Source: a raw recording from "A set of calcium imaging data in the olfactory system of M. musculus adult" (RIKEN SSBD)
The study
In vivo two-photon GCaMP imaging of the adult mouse olfactory system (sensory neuron cell bodies, their axon terminals in glomeruli, and mitral/tufted cells), comparing activity during nasal airflow and during odors at several dilutions.

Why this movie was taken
It is one of many recordings, in a series with benzaldehyde or valeraldehyde under periodic or continuous airflow. Here the label indicates benzaldehyde 1:100 with continuous airflow in place of sniff pulses; the odor itself may be pulsed. The signal is from mitral/tufted cells, inferred to be their dendrites in glomeruli; GCaMP variant not recorded. Both panels show the same 509 x 24 µm strip, 0.66 µm per pixel. Top: fluorescence (gray, fixed contrast, lightly smoothed). Bottom: dF/F against the mean of 47-52 s, blurred 4 µm: black no change, red +30%, yellow +80%, white +150% or more, blue -25%, cyan -50%. 207 frames, 0.106 s apart, each the mean of 3 scans, cover 47.0-68.8 s of a 76 s recording. Odor onset is not recorded; about 54 s is inferred from other trials in the series. No motion or bleaching correction; detector offset not subtracted, so dF/F size is approximate. Nobody chose it for its content; it may be uneventful.

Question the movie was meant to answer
Does mitral/tufted calcium signal change around the odor period under continuous airflow and, if so, where, when and in which direction?

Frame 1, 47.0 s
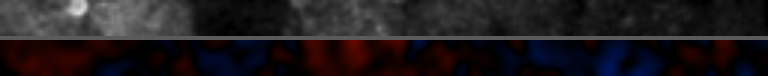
The strip crosses the olfactory bulb's input layer, where mitral and tufted cells probably spread their apical dendritic tufts inside glomeruli. Sensory neurons expressing the same odorant receptor converge on a glomerulus and release glutamate onto these tufts. Periglomerular and short-axon cells inhibit within and between glomeruli, so an odor can excite one glomerulus while suppressing another. GCaMP reports the resulting dendritic calcium, a slower readout of synaptic drive and spiking. In other work, airflow alone can activate sensory neurons mechanically and set a sniff-locked rhythm. Here steady flow removes the imposed sniff pulses, so the test is how benzaldehyde, expected near 54 s, changes output neurons already under constant airflow.

The cells are now in their pre-odor state. Labelled neuropil forms a bright territory about 130 µm wide, large enough for one or two glomeruli, with a compact, roughly 14 µm profile that could be a tufted-cell body. A dark gap of about 60 µm, perhaps a vessel or unlabelled tissue, separates it from dimmer neuropil. Calcium sits modestly above the baseline mean in parts of both territories and slightly below it in the dimmest tissue. These weak, patchy differences may be ongoing activity, but a single frame cannot separate that from noise, especially where GCaMP is dim.

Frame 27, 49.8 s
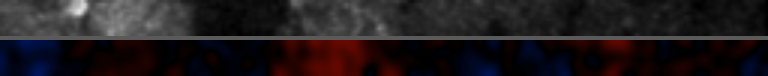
The output neurons show no sustained change in this pre-odor period; their calcium wavers around baseline in separate patches. The dim territory beside the dark gap starts slightly high, sits mostly at or just below baseline from about 47.4 to 49.4 s, then rises by 49.8 s to roughly +8% on average. Brief rises of similar strength appear in the gap at 47.4-47.5 s and twice in distant dim neuropil, near 48.1 and 48.8 s.

These patches are roughly 40-80 µm wide, about glomerulus-sized and much broader than the smoothing. That fits spontaneous bursts shared by sister mitral/tufted cells, whose tufts in one glomerulus are coupled by gap junctions and shared glutamate in other work. Their staggered timing argues against a uniform brightness change, and the structures barely shift sideways, although a small movement in depth could still contribute. The rise confined to the gap makes weakly labelled neuropil more plausible there than a vessel. An odor response must outlast or exceed these fluctuations.

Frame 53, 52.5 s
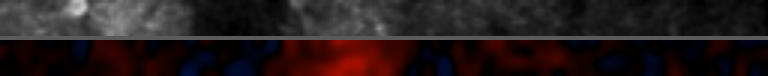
The mitral/tufted tufts in the dim territory beside the gap are rising and falling together, which makes this the most active site before the expected odor. Their calcium drops from above baseline at 49.8 s to roughly 20% below it at 50.7 s, is high again at 51.1-51.6 s, dips at 52.1 s and recovers by 52.5 s. The swing spans about 80-90 µm, while the bright territory across the gap stays near baseline, so one glomerulus is probably acting as a unit.

Repeated troughs suggest rhythmic bursting rather than the isolated bursts I proposed earlier. In other work, external tufted cells burst intrinsically and drive their glomerulus, with periglomerular inhibition helping to shape the pauses. Residual breathing-linked input could also pace it. Local movement in depth remains possible, although structures hold their lateral positions. The 52.5 s peak is one more upswing, not yet an odor response.

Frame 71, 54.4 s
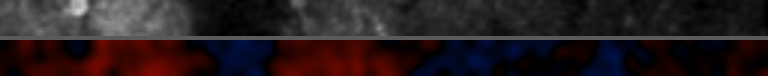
A second glomerulus-sized group of tufts, in the dim neuropil farthest from the bright territory, fires a brief burst around the expected odor onset. Its calcium is near baseline at 53.5 s, holds roughly +15% on average, nearer +30% at its brightest, across about 60 µm from 53.7 to 54.1 s, and is back at baseline by 54.3-54.4 s. The limited extent fits sister cells sharing one glomerulus. So quick a fall suggests a short burst, perhaps cut off by periglomerular inhibition; an odor-driven response would more likely persist, though a transient onset response remains possible. The gap also bursts, to about +12% over some 30-40 µm at 53.1 s and more weakly at 53.5 s, so isolated single-glomerulus bursts are part of ongoing activity here.

The dim territory beside the gap dips at 53.7-53.8 s as the farther burst appears, then recovers by 54.0 s. This trough follows the last by about 1.5 s, the interval already seen there, so it probably would have come anyway and is weak evidence for inhibition between glomeruli. At 54.4 s the bright territory, mostly its gap-side part, and the tufts beside the gap rise to about +10%; only persistence would mark this as odor-driven.

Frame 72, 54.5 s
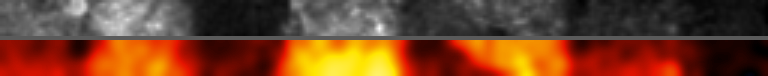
Several glomeruli's mitral/tufted tufts are now excited almost together, in the first event clearly above the spontaneous fluctuations. Within one frame, about 0.1 s, calcium beside the dark gap climbs from roughly +10% to +75% on average, reaching about +100% in places. The next glomerulus-sized group, at baseline until now, is recruited unevenly: its far part averages about +50%, with patches near +70%, while the 40 µm or so closest to its neighbour reaches only about +10-15%. The bright territory splits: the roughly 65 µm nearest the gap rises to about +50%, the rest to about +20%, supporting two glomeruli there. The farthest neuropil responds weakly.

Such steep, near-synchronous onset probably reflects a shared volley of sensory-neuron glutamate, amplified within each glomerulus by tufted-cell bursting and coupling. Its timing fits benzaldehyde's arrival, though a pressure jolt from valve switching could also drive it. The graded strengths probably reflect differing receptor input and inhibition. The gap and far end hardly change, arguing against a general brightness jump. The compact profile, possibly a tufted-cell body, stays near baseline, so it does not visibly share its surroundings' activation.

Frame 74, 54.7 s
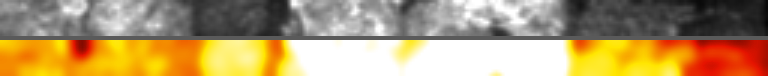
The odor-period volley now recruits nearly every glomerulus in the strip, with no visible suppression. Most of the rise occurs within about 0.1 s, then slows. Tufts beside the dark gap and in the next glomerulus pass +150%, so their peaks are off scale; the next glomerulus, led by its far part, is now excited throughout. The bright territory and farthest neuropil reach roughly +60-80%, and even the far end, about 0.2 s behind, rises to about +30% and is still climbing.

The gap responds about one frame late, with a rounded patch, roughly 40 µm wide, at about +100%. A less active rim separates it from its neighbour, so scattered light alone is unlikely. My possible vessel is better read as a sparsely labelled glomerulus. The lag may mean weaker receptor input, slower to trigger tufted-cell bursting.

The compact profile reaches only about +25% and structures hold position, arguing against a global brightness jump or movement. Such breadth fits concentrated benzaldehyde reaching many receptor types. A valve jolt alone fits poorly: in companion recordings of the same strip, valeraldehyde under the same airflow barely excites the bright territory's outer part, the farthest neuropil or the far end at onset.

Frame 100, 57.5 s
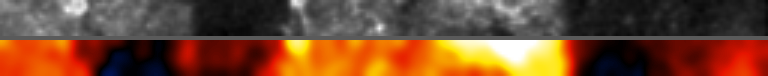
The mitral/tufted tufts follow a regular train of excitatory pulses, one every 0.6 s, while each glomerulus sets its own course around them. Beside the gap, calcium crests off or near the top of the scale at 54.7, 55.4, 56.0, 56.6 and 57.2 s and falls to about +50-60% between. The next glomerulus crests with it, its far half never dropping below about +100%. The bright territory's outer part swings between about +33 and +55%, some 0.1 s later, and the far end later still.

No 0.6 s rhythm preceded the volley, and in a repeat recording the train keeps the same timing from onset, so odor pulses carried in the steady flow are the likely pacemaker, rather than breathing or intrinsic bursting. Elsewhere, mitral/tufted glomeruli also follow fluctuating odor [PMC8127944].

Other glomeruli stop following. The gap falls from above +110% at 54.9 s to about +26% by 55.8 s, leaving small ripples; the farthest neuropil collapses as fast; the far end's crests shrink from about +85 to +32%. The bright territory's gap-side part declines smoothly from +68% to baseline by 57.4 s, with almost no pulsing. Receptor adaptation and periglomerular inhibition could both curtail these responses.

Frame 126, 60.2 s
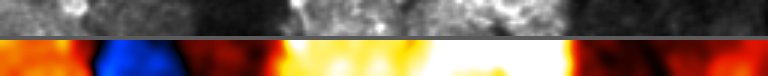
Benzaldehyde-period activity now includes true suppression. Tufts in the bright territory's gap-side glomerulus cross below baseline near 58.0 s and sink steadily to about -17% on average, -25% at their lowest, across roughly 55 µm by 60.2 s. The neighbouring outer part keeps pulsing between about +30 and +55% and structures hold position, so bleaching or movement is unlikely. This glomerulus joined the opening volley, so its response is biphasic. Sustained periglomerular and short-axon inhibition probably lowers its ongoing firing or transmitter release from its sensory axons; reduced airflow-driven receptor input, which sets part of a glomerulus's basal activity in other work [PMC13116878], is also possible.

The tufts beside the gap and in the next glomerulus keep following the 0.6 s train, with crests at 57.8, 58.4, 59.0, 59.6 and 60.2 s. Beside the gap each crest is a little lower, from about +137% to +117%, and the troughs sink too, a gradual adaptation; the next glomerulus weakens less. The suppressed glomerulus shows only ripples of a per cent or two, so its inhibition or input loss outlasts each pulse. The farthest neuropil stays near baseline and is not suppressed.

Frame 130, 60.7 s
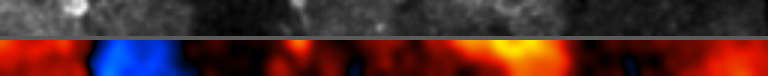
The strongly driven tufts stop firing after the tenth odor-period pulse: calcium beside the gap falls from about +117% at 60.2 s to +10% by 60.7 s, finally halving about every 0.1 s. It drops straight through the +40-60% level where every earlier trough turned, just when the next pulse should be rising. Firing and receptor input therefore probably ceased together, rather than fading by slow adaptation. Ten pulses at 0.6 s make 6 s, so the end of odor delivery is the simplest reading.

The near half of the next glomerulus empties in parallel, but its far half still averages about +50%, with patches near +80%, because it started much higher, clears more slowly or retains some drive. A compact profile with a thin process at the gap border also lags, near +35-45%; if it is a cell body, its larger volume would clear calcium more slowly than fine dendrites.

The suppressed glomerulus stays near -23% without rebounding, so its inhibition, or loss of input, outlasts this collapse. The bright territory's outer part eases to about +25%, without its usual upswing, while the far end stays near +25-30%.

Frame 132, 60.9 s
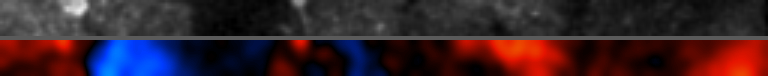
The tufts in the next glomerulus's far half now join the collapse, their calcium dropping from about +50% to +24% on average in 0.2 s, with the brightest patches near +40%. The fall is slower than beside the gap: from a similar level, those tufts lost about 70% in 0.2 s, these about half. A higher starting level therefore does not fully explain the lag; leftover receptor input, or slower calcium clearance in this neuropil, probably contributes.

Beside the gap, patches of tuft slip slightly below baseline, as does part of the gap itself. Inhibition following the pulses could cause this, and would also explain the abrupt emptying, but the dip is shallower than this site's pre-odor troughs, so it is not yet suppression. The compact profile at the gap border fades more slowly, to about +15-25%, still consistent with a cell body.

The suppressed glomerulus remains near -25% and the far end near +25%, so these slower, opposite responses do not follow the collapse. An eleventh pulse, due by about 60.8 s, does not come in any territory, so this is the end of the pulse train rather than another trough.

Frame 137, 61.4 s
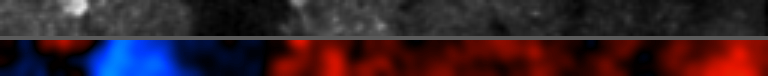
The tufts beside the gap begin to re-excite just as the last strongly driven tufts finish emptying. Calcium beside the gap flickers around baseline until 61.3 s, then rises to about +14% on average, +25% in places, within 0.1 s, with small dendritic profiles brightening in place. The next glomerulus, which shared every odor-period pulse, does not jump with it, so this is probably local activity rather than a late odor pulse. It is one frame and scarcely larger than this site's pre-odor upswings, so renewed spontaneous bursting fits well.

The next glomerulus's far half decays more slowly, from about +24% to +11%, while its near half edges up from 61.1 s, so the two halves level out.

The bright territory's outer part drops to around baseline, ending its long excitation. Its gap-side neighbour stays near -25%, so its inhibition or input loss outlasts excitation next door. The far end also persists, near +20-25%.

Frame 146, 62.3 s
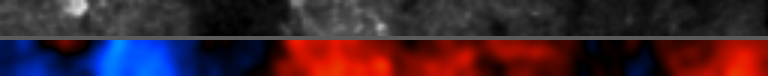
The tufts beside the gap settle into weak, renewed activity of their own. Their calcium reaches about +27% on average at 61.7 s, +35% or more in places, eases to +20%, and returns to about +25% by 62.3 s. These swings are small and lack the 0.6 s pulsing of the odor period, so strong benzaldehyde drive is over, with spontaneous bursting or residual odor on the receptors probably sustaining the rest. The next glomerulus rises only weakly, to about +10-15%. The two probably surged together because odor pulses drove both; without them they part.

The bright territory's outer part slips to roughly 10% below baseline, perhaps as inhibition outlasts its excitation. Its gap-side glomerulus stays near -28% even though the pulses ended about two seconds ago, so its suppression does not need them to continue. The far end holds near +20-25%, which points to slow, glomerulus-specific after-effects or continuing weak input.

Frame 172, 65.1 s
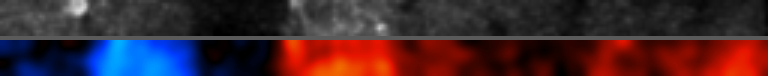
The output neurons now hold two opposite, glomerulus-specific after-states more than 4 s after the odor-period pulses ended. The tufts beside the gap stay excited, averaging about +40% at 63.2 s with patches near +50%, easing to about +26-28% at 63.5-63.7 s and varying between roughly +27 and +40% through 65.1 s. They never empty, unlike their pre-odor swings, so spontaneous bursting alone now looks less likely. Residual benzaldehyde on sensitive receptors, or lasting tufted-cell depolarization, could sustain them. In companion recordings of the same strip, valeraldehyde leaves these tufts about 25-30% below baseline instead, so the after-state depends on the odor. Their activity drops sharply at the next glomerulus, which holds only about +15% in its near half and less in its far half.

The suppressed glomerulus deepens to about -33%, and the dip spreads to its gap-side edge, widening to about 70 µm. Sustained inhibition or loss of airflow-driven input remains plausible. The outer part stays only slightly low, arguing against bleaching as the main cause.

The farthest neuropil bursts again, briefly at 64.0 s and for about 0.4 s from 64.8 s at +11-14%, similar to its pre-odor burst. The far end stays near +25%.

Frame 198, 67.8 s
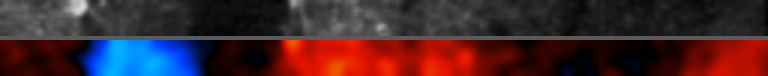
The mitral/tufted cells keep their opposite after-states while a neighbouring inhibition lifts. The bright territory's outer part climbs from about -5% to slightly above baseline by 67.8 s, so its after-dip was temporary, and bleaching, which cannot reverse, is unlikely to have caused it. The suppressed glomerulus instead deepens slightly, to about -36%, with an unchanged sharp border, more than 7 s after the last pulse. Such persistence suggests a lasting fall in its own receptor input, or tonic local inhibition, rather than the brief inhibition that follows a burst.

The tufts beside the gap swell once more, to about +50% on average at 66.6 s with patches above +60%, then ease to roughly +30% without emptying, consistent with maintained drive modulated by bursting. In the next glomerulus, small spots flicker at 66.5-67.4 s, and its near half reaches about +24% at 67.8 s. Individual dendrites may be re-engaging, but one frame cannot show renewed coupling.

The farthest neuropil bursts again at 65.8-66.3 s, to about +15%, so its spontaneous bursting resembles that before the odor. The far end persists near +25%.

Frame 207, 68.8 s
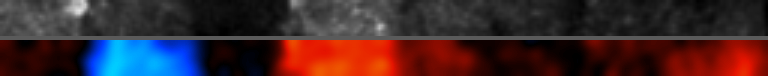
The output neurons end the movie in the same split state, more than 8 s after the last odor-period pulse. The tufts beside the gap swell again within about 0.1-0.2 s, to roughly +45% on average by 67.9-68.0 s, with patches above +60%, hold near +40-45% until 68.6 s and ease slightly by 68.8 s. The next glomerulus does the opposite, its near half fading from about +24% to +10-15%. Its brief rise was therefore not renewed coupling, and the late excitation is probably driven separately within one glomerulus, by residual odor input or persistent tufted-cell depolarization.

The suppressed glomerulus sits at about -37%, with no sign of recovery while its outer neighbour stays near or slightly above baseline. That favours a lasting local loss of receptor input or tonic inhibition, which calcium alone cannot separate. The far end remains near +20-25%.

Under continuous airflow, then, the odor period brought a shared volley, a 6 s train of ten pulses followed by only some glomeruli, and lasting changes in opposite directions afterwards. Although odor timing was not recorded, benzaldehyde pulses are the probable cause: a repeat recording shows the same pattern, and valeraldehyde a different one.

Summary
In the olfactory bulb, sensory neurons expressing one receptor converge on a glomerulus and excite mitral/tufted dendrites there, while periglomerular and short-axon cells inhibit them. GCaMP follows the resulting dendritic calcium. Before 54.4 s, glomerulus-sized groups of tufts fluctuated separately, within about 20% of baseline on average. At 54.5-54.9 s a volley excited every territory, two of them beyond +150%, probably through shared receptor input amplified by tufted-cell bursting and coupling. Responses then diverged. The tufts beside the gap and in the next glomerulus followed ten pulses 0.6 s apart, from 54.7 to 60.2 s, then emptied by 60.7-61.4 s; the bright territory's outer part pulsed more weakly and about 0.1 s later. The gap and farthest neuropil fell steeply by 55.8 s. The bright territory's gap-side glomerulus joined the volley, hardly pulsed, and sank below baseline from 58.0 s, to about -17% by 60.2 s and -37% by 68.8 s. Its outer neighbour dipped about 10% after the train and recovered. The tufts beside the gap remained at about +25-50% late in the movie, and the far end near +20-25%.

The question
Largely answered. Mitral/tufted calcium clearly changes around the expected odor period under continuous airflow, and in both directions. Excitation starts at 54.5 s, spreads within about 0.4 s and stays strong in two adjacent glomeruli until 60.2-60.5 s, far above the fluctuations seen from 47.0 to 54.4 s. It is pulsed at 0.6 s although no such rhythm precedes it, so odor pulses in the steady flow are the likely driver. Suppression of one glomerulus is clear from 58.0 s to the end, beside a neighbour that stays excited or returns to baseline; this argues against bleaching or movement as its main cause. A repeat benzaldehyde recording shows the same pulses, suppression and after-excitation. Valeraldehyde under the same airflow excites a different set of glomeruli, so a valve pressure jolt alone cannot explain the pattern. Odor onset is still unrecorded, no clean-air trial was checked, and the dF/F sizes are approximate and clipped above +150%.

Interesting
1. One glomerulus switches from excitation to suppression that deepens for at least 8 s after the pulses end. The switch repeats in the second benzaldehyde recording; after valeraldehyde the same glomerulus returns to baseline. Lasting inhibition, or loss of airflow-driven receptor input, could cause it, and the cause is open. Imaging sensory axon terminals alongside tufts, with and without GABA receptor blockers, would separate them.

2. Some glomeruli follow all ten 0.6 s pulses while others answer mainly the first. The rhythm is secure, and its likely source is pulsed odor delivery, since it keeps step from odor onset in both benzaldehyde recordings. Why the gap, farthest neuropil and gap-side glomerulus stop following is unknown: receptor saturation, adaptation or inhibition could each do it. Varying pulse interval and dilution, with receptor-terminal imaging, would test this.

3. Tufts beside the gap stay excited after benzaldehyde, while the next glomerulus, driven just as strongly, returns near baseline. After valeraldehyde the same tufts are suppressed by about 25-30% instead. Slow odor clearance at sensitive receptors or persistent tufted-cell depolarization could explain the excitation. I am fairly sure this is an odor-specific after-response, as it repeats. Longer recordings across dilutions, with receptor-terminal imaging, would test it.

